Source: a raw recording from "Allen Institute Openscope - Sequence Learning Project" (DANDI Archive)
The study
Head-fixed mice on a running wheel passively watch three 2 s natural movie clips (A, B, C) while several visual cortical areas are imaged. Random-order sessions come before and after training on the fixed sequence A-B-C, to ask whether cortical neurons come to predict a learned sequence and whether several areas share this.

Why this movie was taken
It is one excerpt of many, not chosen for its content, from a random-order session with three earlier training sessions on record. Awake male mouse 690567 (Cux2-CreERT2;Camk2a-tTA;Ai93), posteromedial visual cortex (PM), 273 µm deep, 57 min into the session. GCaMP6f in upper-layer excitatory neurons brightens when a cell fires. Left: fluorescence. Right: the same field as dF/F against each pixel's median in this clip, 0% black to +56% white; flickering speckle is noise. 142 frames, about 0.42 s apart (4 raw frames averaged), 0-59.32 s; 1.21 µm per pixel; smoothed, motion-corrected by the authors. Grey screen starts at 10.8, 14.8, 16.8, 28.8, 38.8 and 42.9 s; clips fill the rest. Mean wheel speed is 0 until 18 s, 15-58 cm/s during 18-48 s, 0 during 48-54 s, then 18-56 cm/s.

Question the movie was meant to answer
Which cells, if any, change in fluorescence, when, and does this relate to the clips, grey screen or running?

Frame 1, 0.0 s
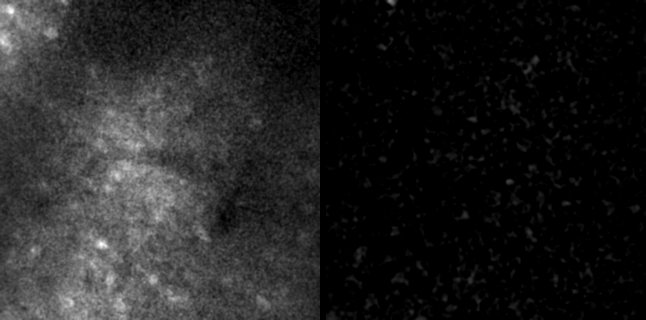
Upper-layer excitatory neurons of posteromedial visual cortex are being watched here, a higher area that receives much of its visual drive from primary visual cortex. When such a neuron fires, calcium enters through voltage-gated channels and binds GCaMP6f, which brightens within tens to hundreds of milliseconds and fades over several hundred more, so each frame sums spiking rather than resolving single spikes. In mouse visual cortex these cells generally fire sparsely and selectively. Running speed tends to go with higher activity in primary visual cortex, but in higher areas the sign of that relation varies [PMC8967903], so no simple boost can be assumed in PM. The recording can test whether particular cells follow clips, grey-screen gaps or the change from rest to running; one short random-order excerpt cannot by itself show that a sequence was learned.

At this moment the mouse is still and a clip is playing, yet the population looks quiet: dF/F holds only scattered faint speckle, with no convincing cell-sized transient. The raw fluorescence is mostly a diffuse haze, probably neuropil made of labelled dendrites and axons, with a few small bright spots that may be somata. Their steady brightness could reflect strong expression or resting calcium as easily as firing. The dark gaps are probably blood vessels or their shadows, where activity would be hard to detect.

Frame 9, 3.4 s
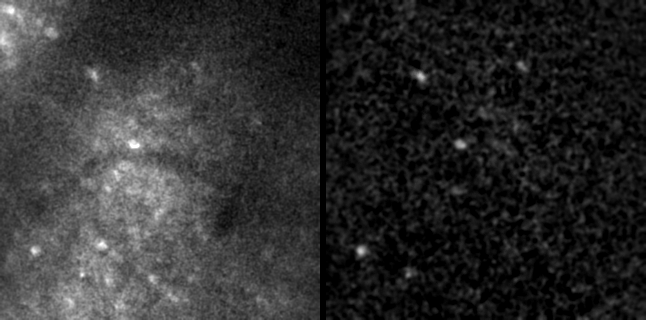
A few neurons have begun firing, one after another, while the mouse sits still and clips keep playing, so running cannot explain these responses. A cell beside the dark upper region and a smaller source further along its edge brighten together by 0.8 s and peak at 1.3 s. The smaller one halves by 1.7 s, as GCaMP6f decay would allow, but the first is still about 33% above baseline at 2.1 s and rises again at 2.5 s, so it must be spiking repeatedly rather than merely fading. Another cell, near the opposite edge, appears by 1.7 s and shares that second rise, reaching about 70% at 2.5 s before declining by 3.4 s, when a fourth lights up just above the central dark band.

Staggered onsets in isolated cells fit sparse tuning to different moments of the clips, though spontaneous firing would look the same without repeats. Clip B comes on at 0.8 s and again at 2.8 s. The first onset coincides with the change, too early to be a secure response to it, the shared rise falls 1.7 s into the clip, and the last onset comes 0.6 s after the second change; each link is tentative.

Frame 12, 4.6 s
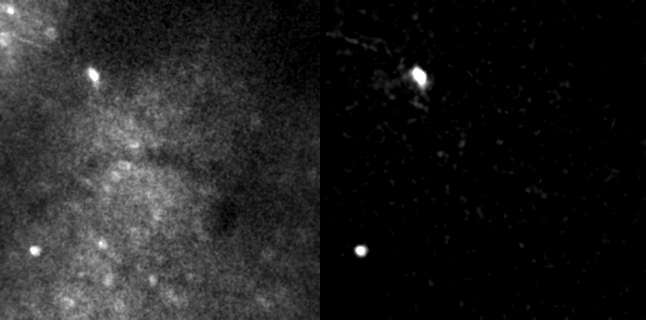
Two neurons that had already fired now respond far more strongly, and almost together: the cell beside the dark upper region and the one near the opposite edge. Both are still only modestly bright at 3.8 s, jump by 4.2 s and stay high at 4.6 s. Such a rise probably reflects bursts that load the cell with calcium faster than it is cleared; display saturation hides the peaks. Meanwhile the cell above the central band fades by 4.2 s, so activity is being redistributed rather than rising everywhere.

The mouse is still, so running cannot be the cause. The onset falls about 1.4 s into the second showing of clip B, near the 1.7 s phase of their smaller joint rise in the first, which favours shared late-clip drive, though two coincidences remain possible. A thin process stretching from this side of the first cell toward the corner cluster brightens at 4.6 s, as that soma peaks, so it may be one of its dendrites filling with calcium. The dF/F background dims at the same moment even over the unlabelled dark region, as expected if screen light reaching the detector follows the clip; the cells' changes are far larger than that.

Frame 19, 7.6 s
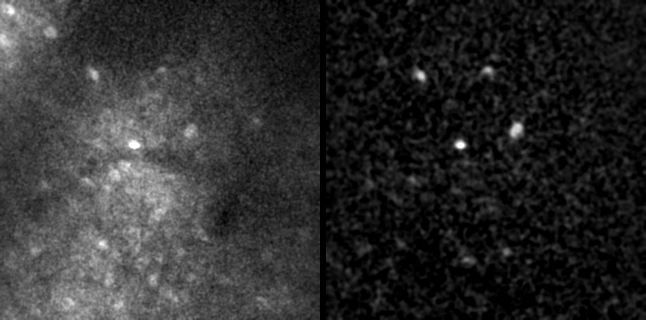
Activity passes to other neurons while one keeps returning at close to the pace of the clips. The cell above the central band rises at 5.0 s, peaks at 5.5 s, is nearly gone by 6.7 s and is bright again at 7.6 s. With its earlier event near 3.4 s, that makes three events about 2 s apart, each within 0.8 s after a clip change (2.8, 4.8 and 6.8 s). Those changes brought up clips B, C and B, so a response to clip onset fits better than one to a single clip's content, but three events cannot exclude spontaneous firing.

The two strongly driven neurons recover at different rates: the one near the opposite edge is gone by 6.7 s, while its partner lingers to 7.6 s, probably through continued spiking or slow clearance of a large calcium load. A corner-cluster cell flashes only at 5.0 s. Around 7.2-7.6 s, a cell on the dark region's border flares and fades, and one beside the central group rises. Running cannot explain any of this.

The thin process dims from 4.6 to 5.0 s, as its likely parent soma passes its peak, which fits dendritic calcium following the cell's firing.

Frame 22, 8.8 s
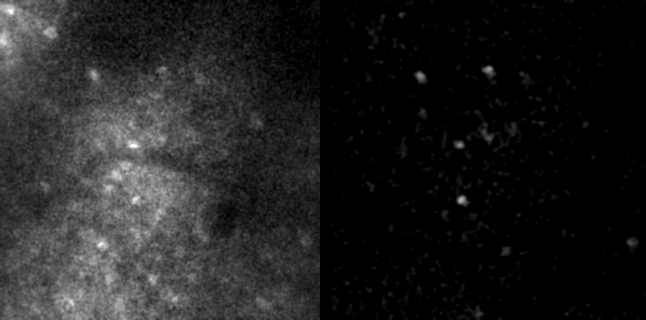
Firing remains sparse but has very different durations from cell to cell. The neuron above the central band drops sharply between 7.6 and 8.0 s, then holds a weak residual signal, so its third event was probably a short burst followed by occasional spikes. Its neighbour beside the central group also dims by 8.0 s and is lost by 8.4 s. In contrast, the neuron beside the dark upper region stays strong at 8.0 s and declines only gradually. Nearly 4 s after its large rise, this favours continued spiking over slow calcium clearance.

By 8.8 s a cell below the central band appears and the one on the dark region's border, lost at 8.0 s, is back; a weaker source near the far edge appears by 8.4 s. These onsets fall at or just before the 8.8 s clip change, so late content of clip B or spontaneous firing fits better than an onset response.

The dF/F background dips by a few percent everywhere, including over the dark region, probably because less screen light reaches the detector late in clip B; the falls in these cells are much larger, so they report a real drop in calcium. The mouse is still motionless.

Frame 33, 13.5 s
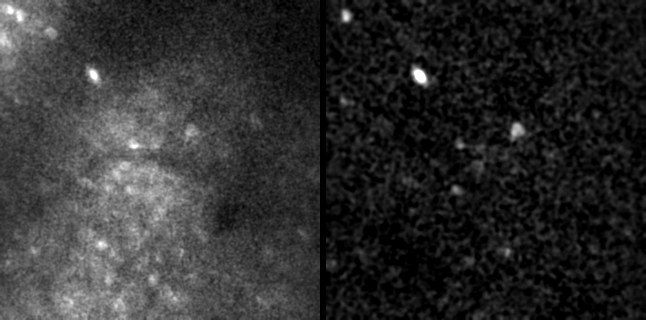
The neuron beside the dark upper region begins another intense response while the rest of the sampled population stays sparse. It is modest at 9.7 s, saturates dF/F by 10.1 s and remains saturated at 13.5 s. That duration makes continued bursting likelier than GCaMP6f decay alone. The rise precedes the grey screen at 10.8 s, so grey onset did not trigger it, and the mouse is still, which excludes running. It comes 1.3 s into clip B, close to the phase of its large rise in an earlier B, but the B clip in between brought no such surge. Its former partner near the opposite edge does not rise with it and returns only weakly at 11.8 s, a second into the grey period, which weakens the shared-content idea. Activity outlasting the clip suggests a persistent or spontaneous bout.

Three other sites fire during or just after the grey period: that former partner, then by 12.6 s one beside the central-band neuron and another low in the field. Both later onsets precede the return of clip B at 12.8 s, so the clip did not start them. The central-band neuron shows no fresh strong event after 8.8 s, even after the B onsets at 8.8 and 12.8 s, weakening its proposed clip rhythm; it reaches only about 16% at 13.5 s.

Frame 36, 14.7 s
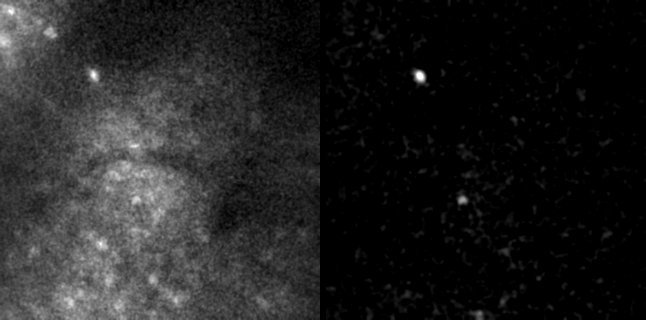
The neuron beside the dark upper region weakens within its long bout. Its dF/F centre is still saturated at 14.7 s, but the bright area is smaller and its signal has fallen from about 73% at 13.5 s to 49%. The bout has by now spanned the end of one clip, a 2 s grey screen and most of the next clip, so no single stimulus epoch explains it.

A neuron on the far side of the central-band cell, bright at 13.5 s, falls sharply by 13.9 s and is lost by 14.7 s. A corner-cluster source and one below the band also fall by 13.9 s, as expected when short bursts end; the tissue does not shift or lose detail over this step, so nothing marks a focus change.

Another neuron below the band, next to the one active at 13.5 s, is faint at 14.3 s and clear by 14.7 s. It stands out although the screen-light background is falling, so it probably fired. The same neuron flashed at 8.8 s, again as a B clip was ending, which suggests late-B content, though two events could be chance. Its rise begins before the 14.8 s grey screen and without running, leaving late-clip content or spontaneous activity.

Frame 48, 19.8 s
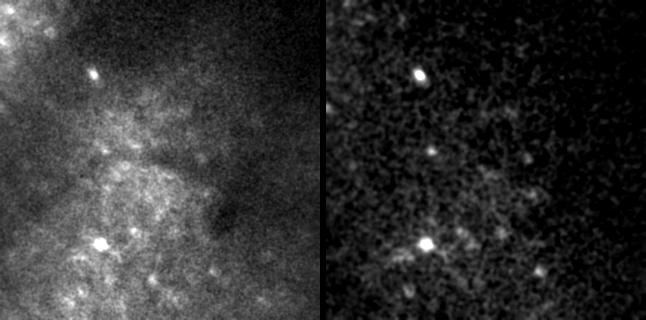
The population shifts from near-silence to broader activity about 1-2 s after the mouse begins running and just after clip A ends 4 s of grey at 18.8 s. Few other neurons respond from 15.6 to 17.2 s. One low in the field is bright at 18.1 s, still in grey, but lost by 18.9 s, when a few weaker sources appear. By 19.4 s a neuron below the band, previously only steadily bright in raw fluorescence, saturates dF/F, and by 19.8 s several others join it, including one just above the band.

The neuropil brightens too, by about 4% at 19.4 s and 7% at 19.8 s. The rise grows with labelling and spares the dark region, and tissue detail neither shifts nor blurs, so it reports calcium in many dendrites and axons rather than screen light or focus. Running-related arousal and renewed visual drive could both contribute, and their overlap prevents separating them.

The neuron beside the dark upper region, down to 44% at 15.1 s, surged again during grey to about 90% at 16.0 s and held 80-95% to 18.5 s, so neither clips nor running were needed to sustain it. It then fades steadily to about 54% at 19.8 s, as running sets in.

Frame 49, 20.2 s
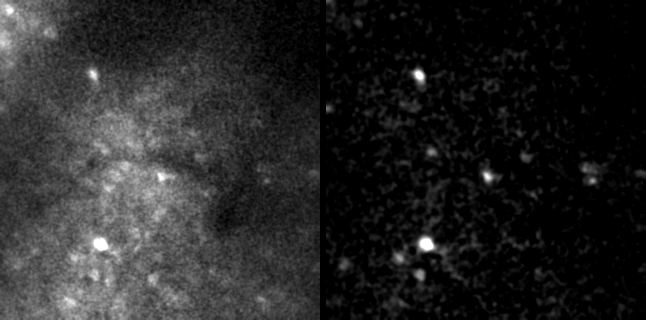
The active set changes within one frame as the mouse keeps running. A neuron at the lower edge of the central band, not evident at 19.8 s, is bright in both raw fluorescence and dF/F by 20.2 s, so it probably fired a burst. The strongly active neuron below the band stays saturated, two sources beside it become distinct, and a faint pair appears near the far edge. Meanwhile the cell just above the band dims and one low in the field is lost.

The neuropil rise of 19.8 s has already fallen from about 7% to 3%, so it was a transient of roughly a second, not the start of a sustained, running-driven increase. Such a short, shared wave of dendritic and axonal calcium fits a brief arousal or clip-onset input better than a steady running signal. The neuron beside the dark upper region keeps dimming, to about 41%, extending a fall that began near 18 s, so its long bout is winding down. The new onset falls about 1.4 s into clip A, so clip content and running remain inseparable.

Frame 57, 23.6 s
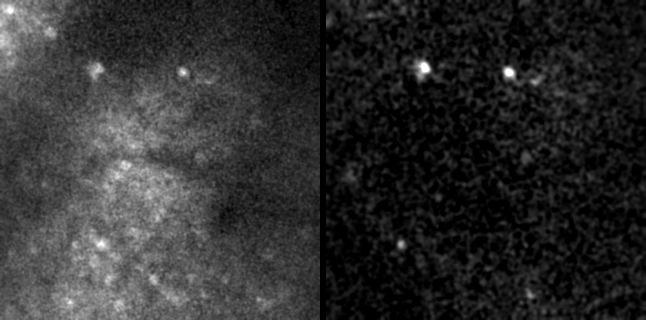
Running does not hold the sampled population in a broadly active state: cells below the central band fall quiet while the mouse keeps running and clip B follows clip A at 20.8 s. The strongest of them is already dimmer at 20.6 s, faint by 21.5 s and nearly lost by 21.9 s, a decay that fits a burst ending, and the neuropil transient is over by 21.0 s. A neighbour flares only around 20.6 s. Brief sources above the band and near the far lower corner show at 21.5 s but fade by 21.9 s.

Activity instead concentrates at the dark upper region. A neuron farther along its border appears by 22.3 s, dims at 23.1 s and brightens again by 23.6 s, suggesting renewed spiking across the change from one B clip to the next at 22.8 s; a faint streak beside it may be a dendrite.

The long bout beside the dark region finally ends: that neuron falls to about 28% at 21.5 s and 16% by 22.3 s. A separate cell about 14 µm away lights up at 21.9 s, which makes the pair look two-lobed, and it dominates by 23.6 s, with a broader outline unlike the compact soma of the first.

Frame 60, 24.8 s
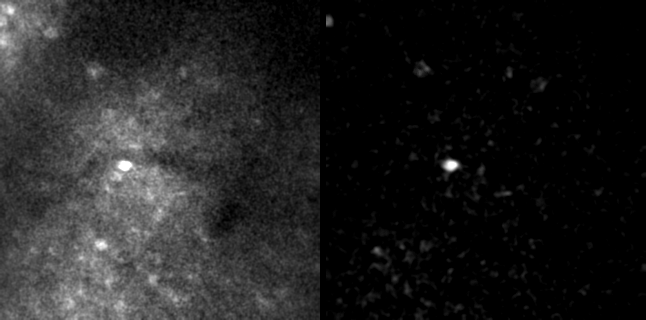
A burst begins in a neuron at the lower edge of the central band just as two neurons beside the dark upper region go quiet. The band-edge neuron is not evident at 24.0 s, saturates dF/F by 24.4 s and stays bright in raw fluorescence at 24.8 s. It lies about 50 µm along the band from the one that fired at 20.2 s, so these are different cells: one fired 1.4 s into clip A, the other 1.6 s into clip B. Another small neuron below the band saturates at 24.0 s, 1.2 s into clip B, and is gone by 24.4 s.

The border neuron and the newly active neighbour of the long-active cell are both strong at 24.0 s, dimmer by 24.4 s and weak by 24.8 s, about as fast as GCaMP6f decays once bursting stops. A faint, broad, ring-like trace marks that neighbour, as expected of indicator in cytoplasm around a dim nucleus; the long-active cell itself is already near baseline at 24.0 s. All of this happens during steady running, so running does not sustain these bursts. The field-wide dF/F dip at 24.8 s matches the end of other B clips and is probably lost screen light, too small to account for the fading.

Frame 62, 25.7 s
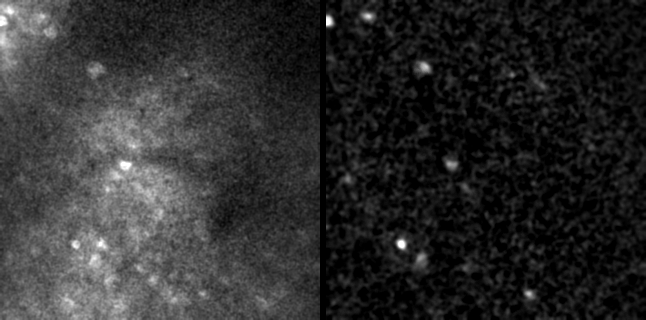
Firing passes to a new set of neurons soon after clip B starts again at 24.8 s, while the mouse keeps running. The band-edge neuron drops from saturated to modest dF/F by 25.2 s, then stays weakly bright at 25.7 s, as expected if a short burst gives way to occasional spikes. Two corner-cluster cells brighten at 25.2-25.7 s, about 0.4-0.9 s into the clip; one was already weakly active from 24.0 s, so early clip content may drive the second but only boosted the first.

By 25.7 s a small neuron below the band saturates dF/F and stands out in raw fluorescence, with a weaker neighbour and another source near the lower edge. This small neuron also saturated at 24.0 s, and both events fall about 1 s into clip B, making it a candidate for a response to that clip. Beside the dark region, the ring-like neighbour of the long-active cell recovers to about 38% through renewed spiking, while the long-active cell stays at baseline.

Speckle returns even over the dark region, as it does early in every B clip, so the background change probably tracks screen light rather than neuropil or focus.

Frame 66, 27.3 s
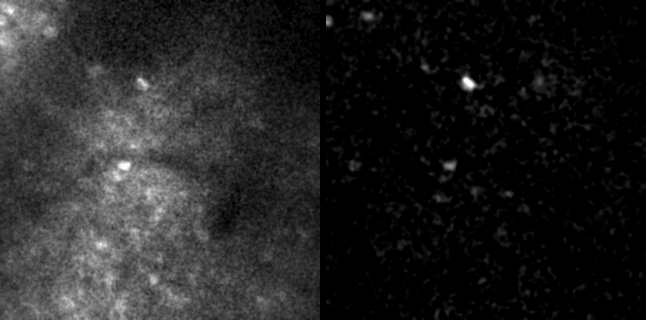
Firing passes through a chain of short bursts while the mouse keeps running. The small neuron below the central band stays saturated at 26.1 s, dims by 26.5 s and is lost by 26.9 s, about as GCaMP6f decays once spiking stops. The band-edge neuron, active since 24.4 s, strengthens modestly at 26.1 s. A cell touching it, about 17 µm centre to centre, then flares by 26.5 s and is nearly gone by 27.3 s, while its partner persists at about 26%. Their separate time courses show that each fires on its own, which a change of focus would not produce.

By 27.3 s a neuron between the dark region and the band saturates dF/F and stands out in raw fluorescence. Its jump follows the change from clip B to clip A at 26.8 s, but a faint signal there at 26.5 s suggests weak firing beforehand, so clip onset may have boosted rather than started its activity. The corner-cluster cells fade in the same step, perhaps as the drive from clip B ends.

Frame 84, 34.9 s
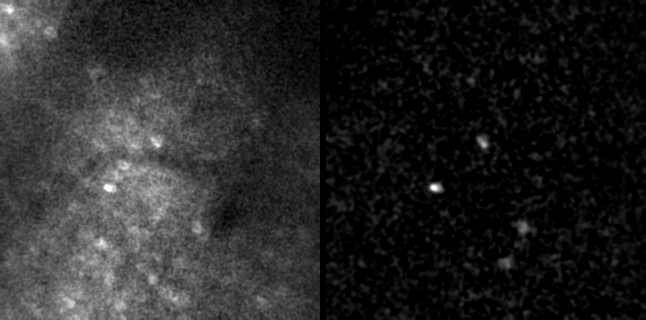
Firing stays sparse through this stretch, even though the mouse keeps running, so running alone does not keep these neurons active. The neuron between the dark region and the band and the band-edge cell are both lost by 28.6 s, so the grey screen at 28.8 s did not silence them. Grey is not wholly silent: at 29.0 s the neuron below the band that led the 19.8 s event brightens again, and at 29.4 s a compact source beside the dark region saturates dF/F. Both are weak by 29.9 s, so these are isolated bursts that no clip can have driven, unless by its offset.

At 31.1 s a corner-cluster neuron saturates dF/F and brightens in raw fluorescence, along with a cell at the field's edge. Clip C started at 30.8 s, so early-clip drive is plausible. The corner cell is nearly lost by 32.0 s, when yet another source near the dark region is bright for one frame.

A weaker neuron low in the field, beside a dark gap, is visible by 33.7 s and persists at 34.9 s. Two cells flanking the band are bright by 34.5 s, one saturated. That is 1.7 s into clip C and before clip A begins at 34.8 s, so late-clip content or spontaneous firing is likelier than an onset response.

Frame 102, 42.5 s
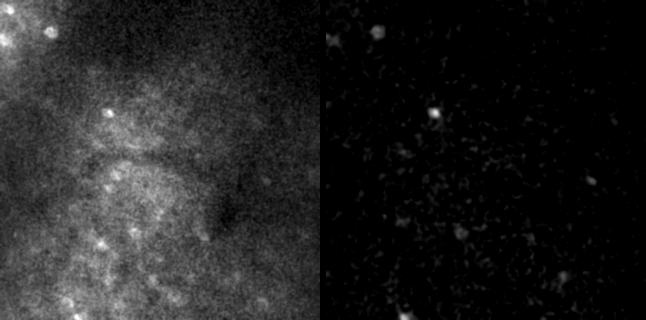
Firing keeps turning over among small groups of neurons while the mouse runs throughout, again showing that running alone sustains none of them. The saturated cell below the band is lost by 36.2 s and its partner above is weak, as a close pair farther above the band lights up; by 37.4 s almost everything is quiet.

One member of that pair brightens briefly at 37.9 s and again, in raw fluorescence and dF/F, at 42.5 s. Its events at 36.2 and 42.5 s fall 1.4 and 1.6 s into clip A, so it may prefer that clip's late content, but the middle one comes 1.1 s into clip C and no strong event came in the A clips at 18.8 and 26.8 s. A corner-cluster neuron and one at the lower edge are also bright at 42.5 s.

During grey, a lone neuron within the dark upper region is bright by 39.1 s, only 0.3 s after the clip ended, saturates dF/F at 39.5 s and fades by 40.4 s, perhaps responding to clip offset or firing spontaneously. Apart from it, grey is nearly empty. That region therefore contains detectable cells and is not simply a blind vessel shadow.

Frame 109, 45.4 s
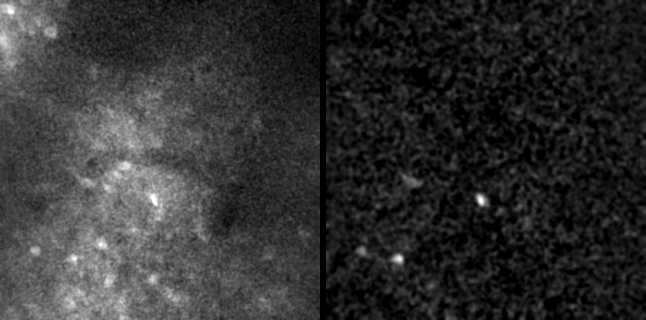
The population falls nearly silent during the 42.9 s grey screen, and a different small group fires once clip B starts at 44.9 s, with the mouse running throughout. The corner-cluster and lower-edge neurons are largely lost by 42.9 s, while the active member of the pair above the band fades stepwise and is gone by 43.8 s. That slower decline fits GCaMP6f clearance, perhaps with a few late spikes, after a burst that began before grey.

A neuron below the band is modestly active at 44.6 s, dims at 45.0 s and saturates dF/F by 45.4 s. The strong rise, 0.5 s into the clip, may be visually driven, but the weaker event came during grey and cannot be. Two neurons lower down also appear at 45.4 s in both raw fluorescence and dF/F, consistent with early-clip drive. One of them is the cell near the opposite edge that surged at 2.5 and 4.2 s, also in clip B but about a second later in it, so it does not follow one fixed moment of that clip.

A streak beside the band may be a dendrite. The background rises even over the dark region, as at other B onsets, probably as screen light reaches the detector, so it says nothing about neuropil.

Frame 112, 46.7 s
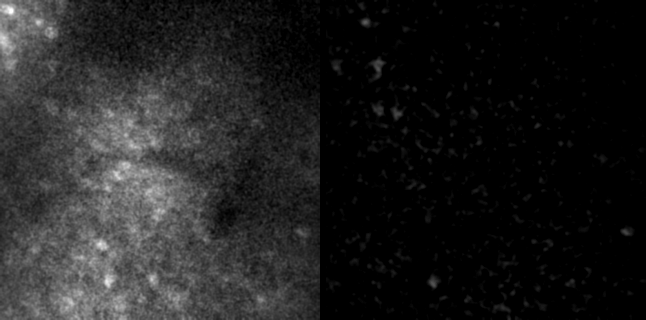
Firing passes to another small set of neurons partway through clip B, while the mouse keeps running. The neuron below the band and the brighter of the two lower cells both drop sharply by 45.9 s. The first is lost by 46.3 s, but the second lingers weakly until then. The falls resemble GCaMP6f decay after short bursts, and fit drive by early clip content that has passed.

A neuron near the far edge flares at 45.9 s, about 1 s into the clip. Its ring-like outline in raw fluorescence is expected of GCaMP filling cytoplasm around a dim nucleus. It is faint by 46.3 s, so the burst was brief. The small neuron that fired about 1 s into clip B at 24.0 and 25.7 s brightens weakly at 45.9 s too, at the same point in the clip. A source above the band is modestly active at 45.9-46.3 s, and a neuron low in the field joins by 46.3 s, staying bright in raw fluorescence.

At 46.7 s even speckle over the dark region collapses, as at the end of other B clips, so this dip is probably lost screen light, not sudden population silence.

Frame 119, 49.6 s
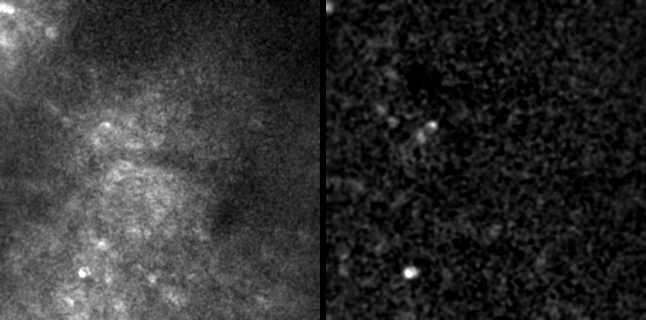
Small-group firing continues as the mouse stops running, with no clear population-wide rise or collapse when it stops. A neuron above the central band and one in the corner cluster jump together at 47.1 s while the mouse still runs, about 0.2 s after clip C starts at 46.9 s. The corner cell also fired 0.3 s after C started at 30.8 s, which favours a fast response to that onset, though not every C showing has evoked it. The corner cell dims by 47.5 s; the other stays saturated, then is faint by 48.0 s, as expected after a short burst.

With the wheel still, a neuron at the band edge is bright at 48.8 s and lost by 49.2 s. A close pair above the band then strengthens from 49.2 to 49.6 s, when a low neuron, ring-like in raw fluorescence, saturates dF/F. These later rises follow both the start of clip B at 48.9 s and the stop, so their causes overlap.

The background dips again at 48.8 s, late in clip C. It does so whether the mouse runs or sits, as expected of screen light rather than movement.

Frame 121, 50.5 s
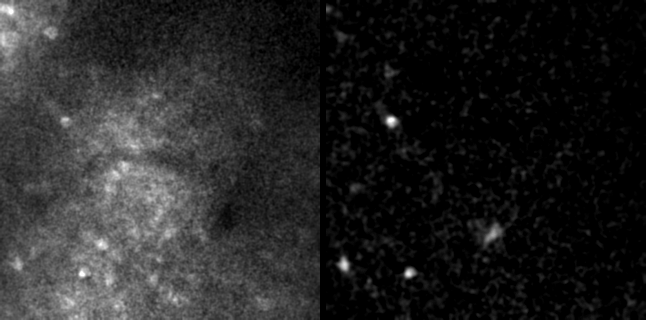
Firing moves to another small set of neurons while the mouse sits still, so ongoing running is not needed for these bursts. The close pair above the central band collapses by 50.1 s, consistent with a short burst ending, while the ring-like low neuron stays saturated then and only starts to dim at 50.5 s, probably because it spiked for longer.

A neuron between that pair and the corner cluster builds from faint at 49.6 s to saturated at 50.5 s, suggesting accelerating spiking. Another near the field's edge rises sharply in the last step. Both also stand out in raw fluorescence as background dF/F falls, which favours real firing. The rises come 1.2-1.6 s into the inferred clip, fitting later clip content better than its onset, or spontaneous activity.

A faint tail on the building neuron may be a dendrite. The irregular patch growing below the band lacks a clear soma in raw fluorescence, so it could be neuropil or an out-of-focus cell.

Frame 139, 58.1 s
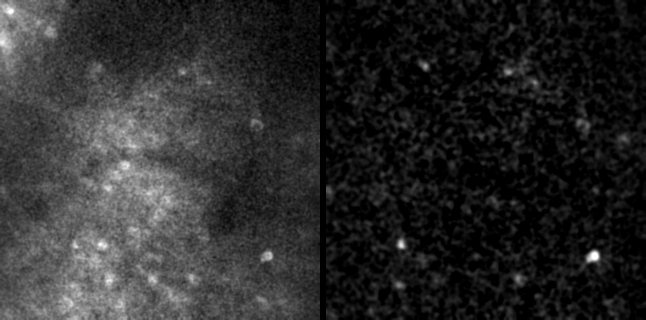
Small groups of neurons keep taking turns across the return to running at 54 s, with no abrupt change in the sampled population. While the mouse is still, the building neuron is lost by 51.3 s and the ring-like low neuron by 51.7 s, as one corner-cluster cell brightens. By 52.6 s a corner neighbour saturates dF/F in its place and is already fading at 53.0 s, when a low neuron is bright. Both began before clip B came on at 52.9 s, so that onset did not drive them. The field-edge signal moves between adjacent positions, so it probably comes from more than one cell.

Two neurons above the band are bright by 53.8 s, before running resumes, and still bright at 54.3 s, so running did not start them; both are lost or weak by 55.5 s. Once the mouse runs, single cells flash in turn: one below the dark region at 55.1 s, a corner cell at 56.0 s, and a neuron near the dark region at 56.8-57.2 s that has largely faded by 58.1 s. One beyond the dark gap fires at 56.8 s and again at 58.1 s. The small neuron that fired about 1 s into clip B at 24.0, 25.7 and 45.9 s does so again from 57.6 s. The low neuron bright at 53.0 s is also visible at 55.5-56.8 s, so it was active in both states.

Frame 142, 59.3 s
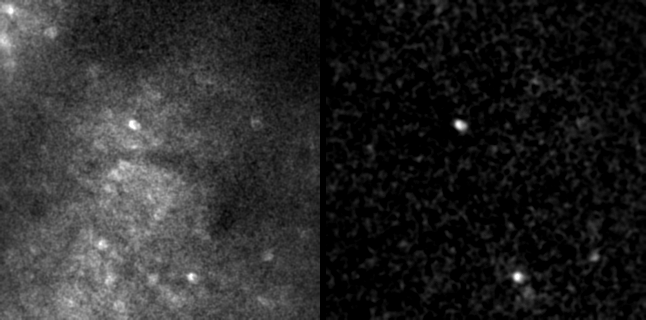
The excerpt ends with a few neurons still firing in turn, now while the mouse runs. The neuron beyond the dark gap fades stepwise from saturation at 58.1 s to a faint trace at 59.3 s, consistent with GCaMP6f clearance after a burst, perhaps with a few late spikes. The low, clip-B-associated neuron is lost by 58.9 s as clip C begins, while its neighbour stays bright in raw fluorescence without a dF/F signal, so that steady brightness probably reflects expression or resting calcium rather than firing.

Another low neuron, weak at 58.1-58.5 s, saturates by 58.9 s, too close to the clip change there to be securely onset-driven. A neuron above the band jumps from undetectable to saturated at 59.3 s, about 0.4 s into clip C. It is the cell that jumped at 47.1 s, 0.2 s into clip C, but five other C showings left it silent.

Across the minute, individual cells clearly fire, and on average fewer of them during grey than during clips, while running makes no consistent difference. A few cells look tied to one clip, but with five to twelve showings of each and many cells to choose from, tuning stays unproven, and sequence learning cannot be judged here.

